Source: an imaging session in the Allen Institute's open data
# A motor cortex neuron that earned water without learning when to fire

For 25 minutes, one neuron in a mouse's motor cortex controlled a water spout. Success rose from 20% of trials to about 40%, which looks like learning. But the neuron ignored the start cue and fired just as often after failed trials, when the spout was locked. Its resting activity would have earned nearly the same share of rewards as it won over the whole task.

What the spout followed was something this cortex already did. The tissue moved among three modes. Much of the time it idled in a slow, shared rhythm. About three times a minute the rhythm weakened, and a loose group of cells, including the one wired to the spout, fired for a couple of seconds. Far more rarely, a different group of nine normally quiet cells switched on for as long as 19 seconds. The task paid for the second mode.

## The circuit and the experiment

Excitatory neurons in layer 2/3 of primary motor cortex combine input from the thalamus and other cortical areas, and pass it to the deeper cells that send commands toward the body. They fire sparsely. A brain-computer interface tests how flexible they are by making reward depend on one of them. In other studies, mice raised the activity of such a neuron within 15 minutes. When the chosen neuron already belonged to a trained movement, they simply kept making that movement (Hira and colleagues, 2014, as reviewed by Hira, Neurophotonics, 2024).

Here, 22 hand-picked cells were imaged about 19 times a second, 125 µm deep, in a head-fixed, 25-week-old female mouse. Her excitatory neurons made the calcium indicator GCaMP6s, which brightens when a cell fires. Activity is given as the percentage rise over resting brightness. The "shared signal" is the median across cells. It probably comes mostly from neuropil, the mesh of axons and dendrites around the cell bodies.

Each trial began with a sound. Activity in the "conditioned neuron" then stepped the spout toward the mouth. If it covered about 6 mm within 10 seconds, a lick released water. Each trial ended with about 2.5 seconds of light, apparently just a masking flash (a decoy used in optogenetic experiments), during which the spout no longer followed the neuron. The mouse won 35 of 103 trials. Spout steps followed the neuron's brightness by about 0.1 seconds throughout, so the neural and behavioural clocks agree.

The cells were also recorded at rest, for 3.6 minutes before the task and for two periods totalling 11.6 minutes afterwards. The later periods apparently included masking flashes. The mouse's earlier training is unknown, and no measures of pupil, face or limbs were available. All measurements below come from this one session.

## Nine quiet cells share a rare, long episode

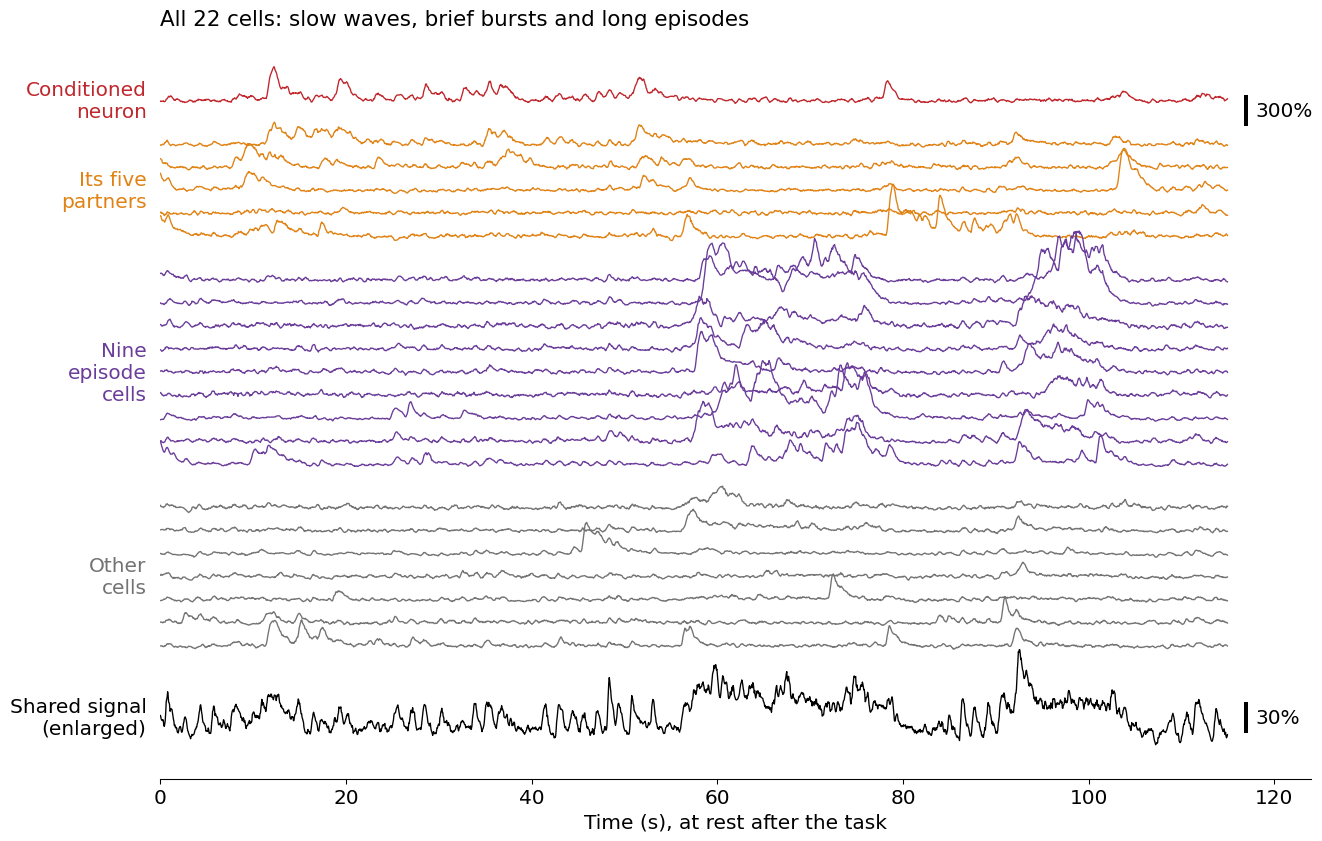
The figure shows all three modes within two minutes of rest. Slow waves run through the shared signal (black), the conditioned neuron and its partners fire briefly (red and orange), and nine other cells twice switch on together (purple), lifting the shared signal with them.

Such episodes occurred seven times in 40 minutes, three times during the task and four times after it. They lasted 6 to 19 seconds and filled only 3% of the recording. The nine cells averaged 168% above baseline during episodes and 16% outside them. All nine at least doubled in brightness in five of the seven episodes. Six episodes came as three pairs, with onsets 26 to 33 seconds apart.

The rest of the circuit did not follow. The other 13 cells averaged 26% during episodes and 29% outside them, which rules out a general brightening. The conditioned neuron and its partners were, if anything, quieter, at 23% against 36%, although the conditioned neuron did fire strongly in one episode. The brain shifted sideways by about 1 µm or less in five episodes. In the two longest it moved 2 to 4 µm, but stayed displaced after the cells fell quiet. Within an episode, members rose and fell at different moments, so they are separate cells and not one source seen nine times.

The likeliest explanation is a sustained behaviour with its own set of motor cortex neurons. Grooming would fit the duration and the repeated bouts, but that is a guess, and struggling would fit too. Light may help to set it off, since two of the three task episodes took off late in a flash. A local seizure seems less likely, because most cells were spared. Whatever the cause, two-fifths of this sample had a strong shared role that the first rest period never revealed. A cell that looks silent for several minutes may be waiting for its behaviour.

## The conditioned neuron rose only to about its resting rate

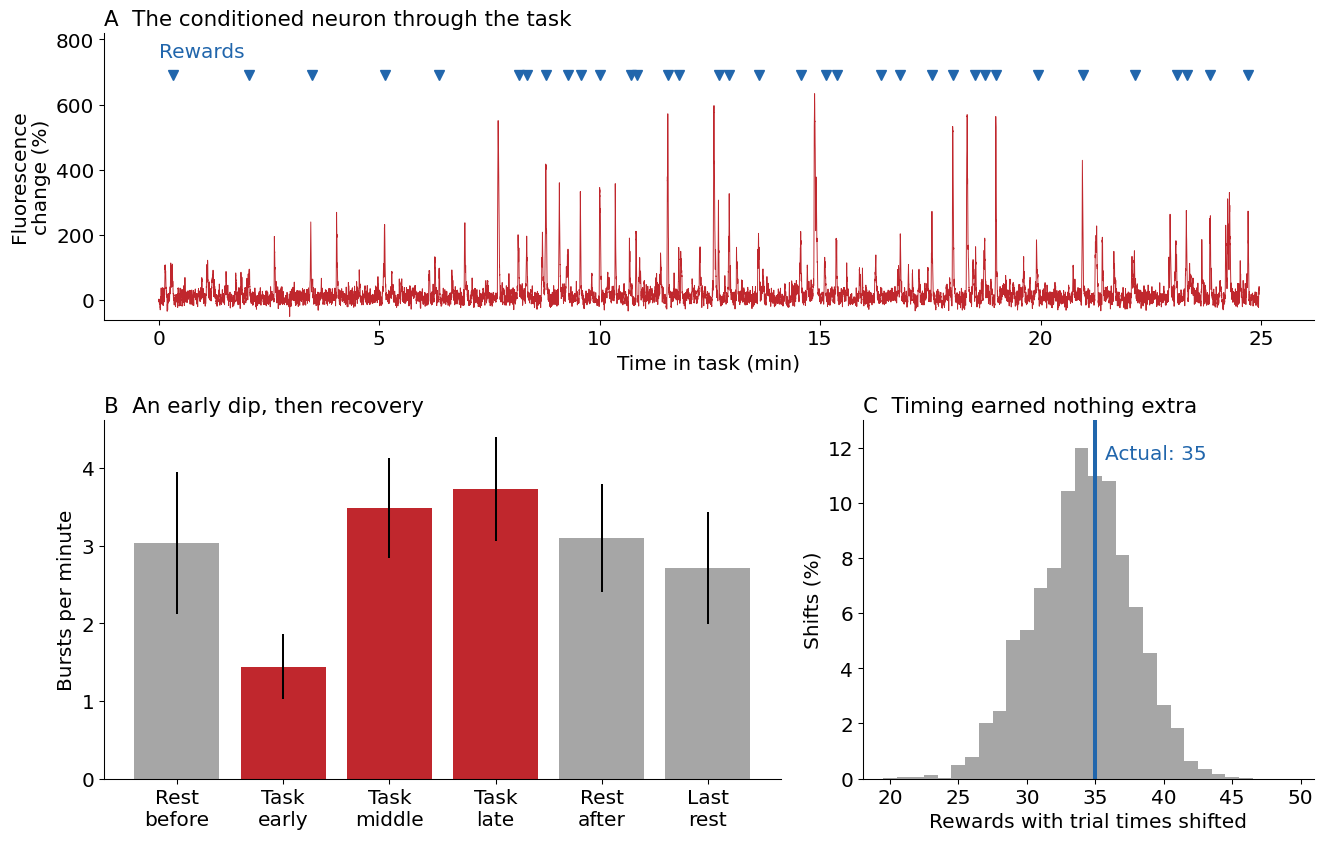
The conditioned neuron fired in isolated bursts, counted here whenever its brightness at least doubled. It made 72 during the task (panel A). A typical burst reached 190% and lasted 2.3 seconds, a time stretched by the slow indicator. Bursts occurred in 34 of the 35 successful trials.

Across thirds of the task, the neuron produced 1.4, 3.5 and 3.7 bursts per minute, and success went from 20% to 43% and 39%. The improvement came at about eight minutes. The experimenter raised the threshold slightly at three minutes and eased it only at about 15, so those changes cannot explain it.

The rest periods put the rise in a different light (panel B, where the lines show counting error). The neuron already produced 3.0 bursts per minute before the task, and it produced 3.1 and 2.7 afterwards. The unusual period was the first third of the task, at half the resting rate (p = 0.03). The later rate was 1.2 times the resting rate, with a 95% interval of 0.8 to 1.8. Fed through a model of the spout, the three resting recordings would have won 32 to 34% of trials. The real figure was 34%.

The gain may thus have been a recovery. One guess is that the start of the task briefly suppressed whatever behaviour drives this cell, and that the behaviour returned as the mouse settled. But the later rests could carry a trained increase, and the first rest, with only 11 bursts, cannot establish the dip alone (p = 0.11). The neuron may even have been chosen for being active then.

Some evidence does favour learning. The neuron's rise was the second largest among the 22 cells, and its three most active partners did not share it. Its seven largest bursts, above 500%, all came during the task, whereas none at rest exceeded 450%. An effect of reward therefore remains possible, although the rate after the task was no higher than before it.

## The cells largely ignored the trial's signals

A neuron under skilled control should fire when firing pays. This one produced 3.2 bursts per minute while the spout could move, and 3.4 per minute in the pauses after failed trials, when it could not. The model of the spout, which reproduced 97 of the 103 real outcomes, makes the same point. Sliding the trial times randomly along the neuron's activity yielded 34 rewards on average, with 95% of results between 27 and 41 (panel C above). The mouse got 35. The rate did fall to 1.2 per minute between a success and the next trial. It also dipped after unrewarded bursts, to about 2 per minute, so water may not be the cause.

None of the 22 cells responded reliably to the start cue, or to the onset of the flash after a failed trial. The shared signal showed faint effects. It rose by 3% when the flash ended. It also rose by 5% at the start of trials that followed a reward, but not after failures (both rises p ≈ 0.01). As such a trial starts, the spout withdraws from beside the mouth, so that response may reflect touch or movement more than the sound.

The task may have given little reason to learn timing. The spout was live for 60% of the session and bursts at other times cost nothing, so firing at random earned water about every 43 seconds.

## A slow rhythm runs through the whole field

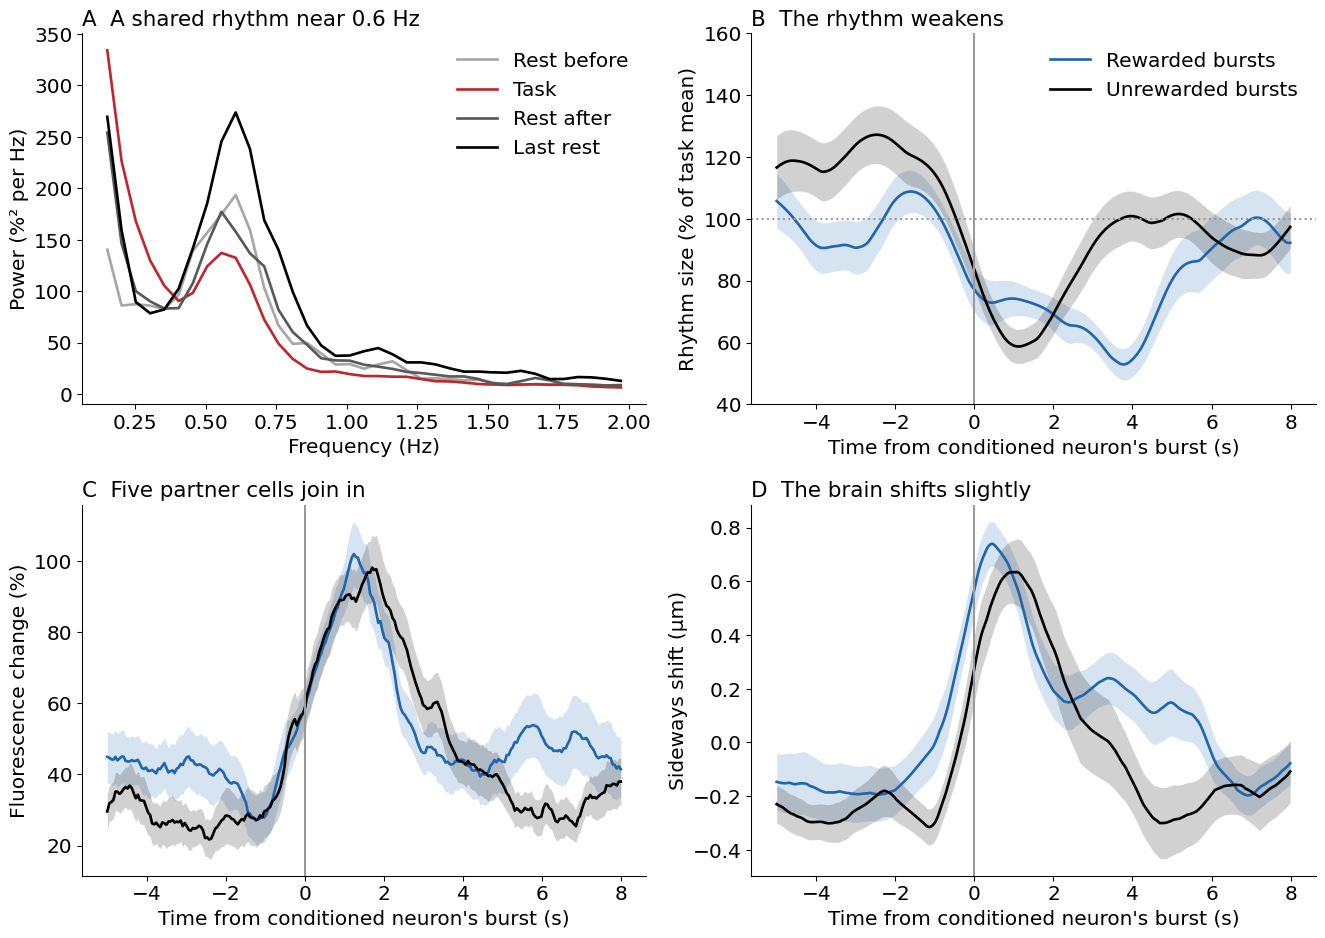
Between bursts, the tissue pulsed about once every 1.7 seconds. The rhythm peaked at 0.57 to 0.64 Hz in the task and in all three rest periods (panel A). Each wave raised the shared signal by about 25%, lasted about 0.6 seconds, and rose faster than it fell. The waves appeared in all 22 cells nearly in step, with offsets of at most about 0.12 seconds. They were somewhat weaker during the task and strongest in the last rest period.

The waves were unrelated to brain motion, measured about once a second, with correlations below 0.1. Their presence even in otherwise silent cells suggests synchronous activity in the surrounding neuropil. They also reached the spout. About 43% of its steps occurred outside bursts, and 62% of those fell on the high half of a wave, against 43 to 55% by chance. Part of the feedback from this "single neuron" thus reported the state of the tissue around it.

Other work shows that motor cortex neurons undergo large, slow voltage swings during quiet wakefulness, and that movement suppresses them (Schiemann and colleagues, Cell Reports, 2015). Those swings were faster, at 1.5 to 4 Hz, and were measured in deeper cells. The rhythm here may be a slower relative, reflecting a still or drowsy mouse.

There is a less benign possibility. Some mice engineered to make GCaMP6 have brief epileptiform discharges at about 0.1 to 0.5 Hz, and these have been seen occasionally with the indicator gene used here (Steinmetz and colleagues, eNeuro, 2017). The present waves varied continuously in size and faded during activity, which suits an idling rhythm. Only an electrical recording could settle the matter.

## Bursts belong to a group event that predates the task

When the conditioned neuron fired, the circuit changed state. In the first two seconds of a burst, the rhythm shrank to 73% of its average size if the burst won water, and to 65% if it did not (panel B above; shading shows standard errors). It shrank to 61% for the 17 bursts made while the spout was locked. Neither water nor a moving spout was therefore needed. The rhythm also fell to about 65% during the nine-cell episodes, so both active modes displace it.

Thirteen of the other 21 cells brightened with the bursts, but much of that was the shared signal. Five cells rose beyond it even when no reward followed. These partners gained 43% with rewarded bursts and 60% with unrewarded ones (panel C). Neither they nor the conditioned neuron clearly led. The group was loose. A typical burst involved two of the five, and about two-thirds of their own bursts came without the conditioned neuron.

The partnership existed before the task. In the first rest period, the same five cells rose on average 31% above the shared signal with the conditioned neuron's bursts, two of them clearly. In the two later periods they rose 32% and 22% (each p < 0.001). The pattern across cells correlated at 0.78 between the first rest and the task, and at 0.88 between early and late task bursts. The other cells could even reveal when the conditioned neuron was bursting. They ranked a burst moment above a non-burst moment 85% of the time in the earlier rest, and 84% of the time in held-out parts of the task, where the shared signal alone did nearly as well.

The brain also moved. During task bursts it shifted sideways by about 0.8 µm, in the same direction 83% of the time (panel D), and by a similar amount in depth. That is far too little to plausibly triple a cell's brightness, and larger shifts did not go with larger bursts. It does suggest that the mouse moved her body. The probable mechanism is a common drive, tied to a small movement or a moment of arousal, that interrupts the rhythm and recruits this group.

The link was looser at rest, when brain shifts were smaller and less consistent. The rhythm still fell to about 70% during bursts before the task, but only to about 90% in the two later periods. The neuron can evidently fire without the full change of state.

## Drinking recruits two cells and keeps another silent

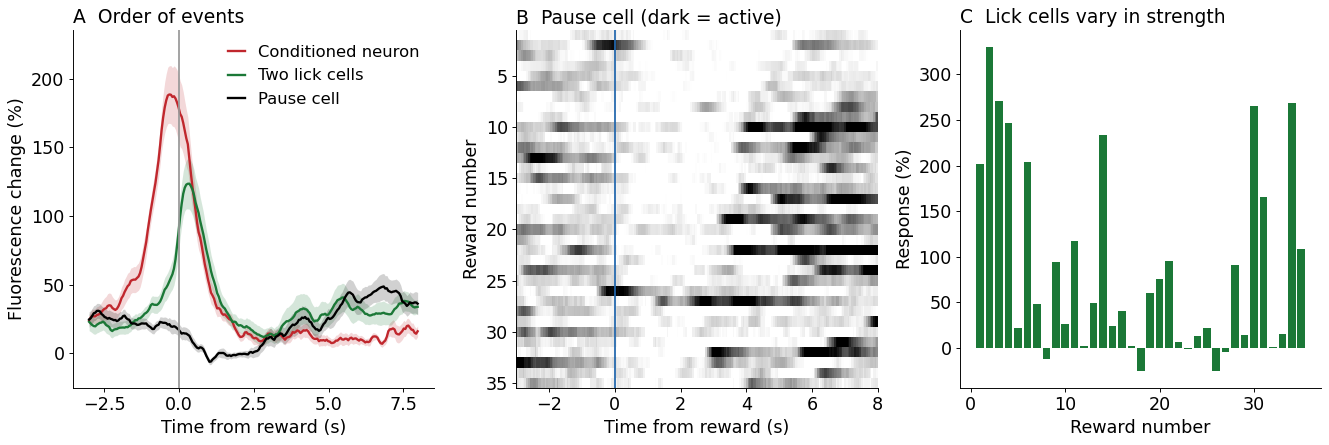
Success unfolded in a regular order (panel A). The conditioned neuron peaked about 0.35 seconds before the water. The mouse licked a median of 0.17 seconds after the spout arrived, and continued at about seven licks per second for 1.6 seconds. Two other cells peaked 0.2 and 0.4 seconds after the water, rising by 87% on average over the first second. One of the episode cells responded more weakly.

These two "lick cells" may signal mouth movement or contact more than reward itself. They also rose, by 45% on average, at the start of 28 licking bouts that brought no fresh water. However, the median rise was only 11%, and 22 of those bouts came within seconds of a reward. Their response to water was brief, and was already fading while the mouse was still licking.

Another cell did the opposite (panel B). This "pause cell" was active 27% of the time overall, but only 3% of the time in the three seconds after a reward (p ≈ 0.001). By about six seconds it was active 40% of the time. Its silence began before the water, with only 7% activity in the preceding second. Unrewarded bursts of the conditioned neuron also quietened it, though more briefly. Two to four seconds after such a burst it was active 20% of the time, against 2% after a rewarded one. It may prefer stillness. Local inhibition recruited by movement could explain this, as could the loss of input that comes with the slow rhythm. The rhythm stayed at 62% of its usual size one to three seconds after water.

## Timing held steady while strength wandered

These cells kept their places in the sequence. Between the first and second halves of the rewards, their response time courses correlated at 0.92 and 0.71 for the lick cells and 0.75 for the pause cell. The conditioned neuron reached 0.98, as expected of the cell that triggers the reward. The median over all 22 cells was only 0.47, as many had little response of their own to repeat.

Strength was much less stable (panel C). The lick cells rose by 213% over the first six rewards, 41% over the next 23, and 137% over the last six. Those divisions were chosen by eye, but successive responses did resemble each other more than chance allows (p = 0.02). Earlier work found that cells firing after reward weaken during conditioning (Hira and colleagues, 2014). The initial fall fits that result. The late return does not, but it rests on four rewards and is only suggestive (p = 0.08).

Licking bouts followed a similar course, averaging 2.3, 1.6 and 2.2 seconds. From one reward to the next, however, bout length predicted the response poorly (correlation 0.26, p = 0.14). A slow change in the vigour of face movements, which a lick sensor would miss, is a reasonable guess.

## What remains open

Some cells lost up to 72% of their resting brightness during the task and regained most of it afterwards, which points to an optical cause. The conditioned neuron lost 14%. Activity was measured against a moving baseline, but slow changes in individual cells still deserve caution.

Between the two later rest periods, 33 light pulses of two seconds each blinded the detector. No cell was reliably changed 1.5 to 3.5 seconds afterwards, and what the cells did during the light is unknown. The mouse had received two brain injections of unrecorded content, so a light-sensitive protein cannot be excluded.

The main unknown is what the mouse was doing. Video could show whether the brief bursts and the long episodes correspond to two particular movements. The neural evidence already shows that a doubling of success, measured from the first trials, need not mean that a neuron has gone beyond what it did at rest.

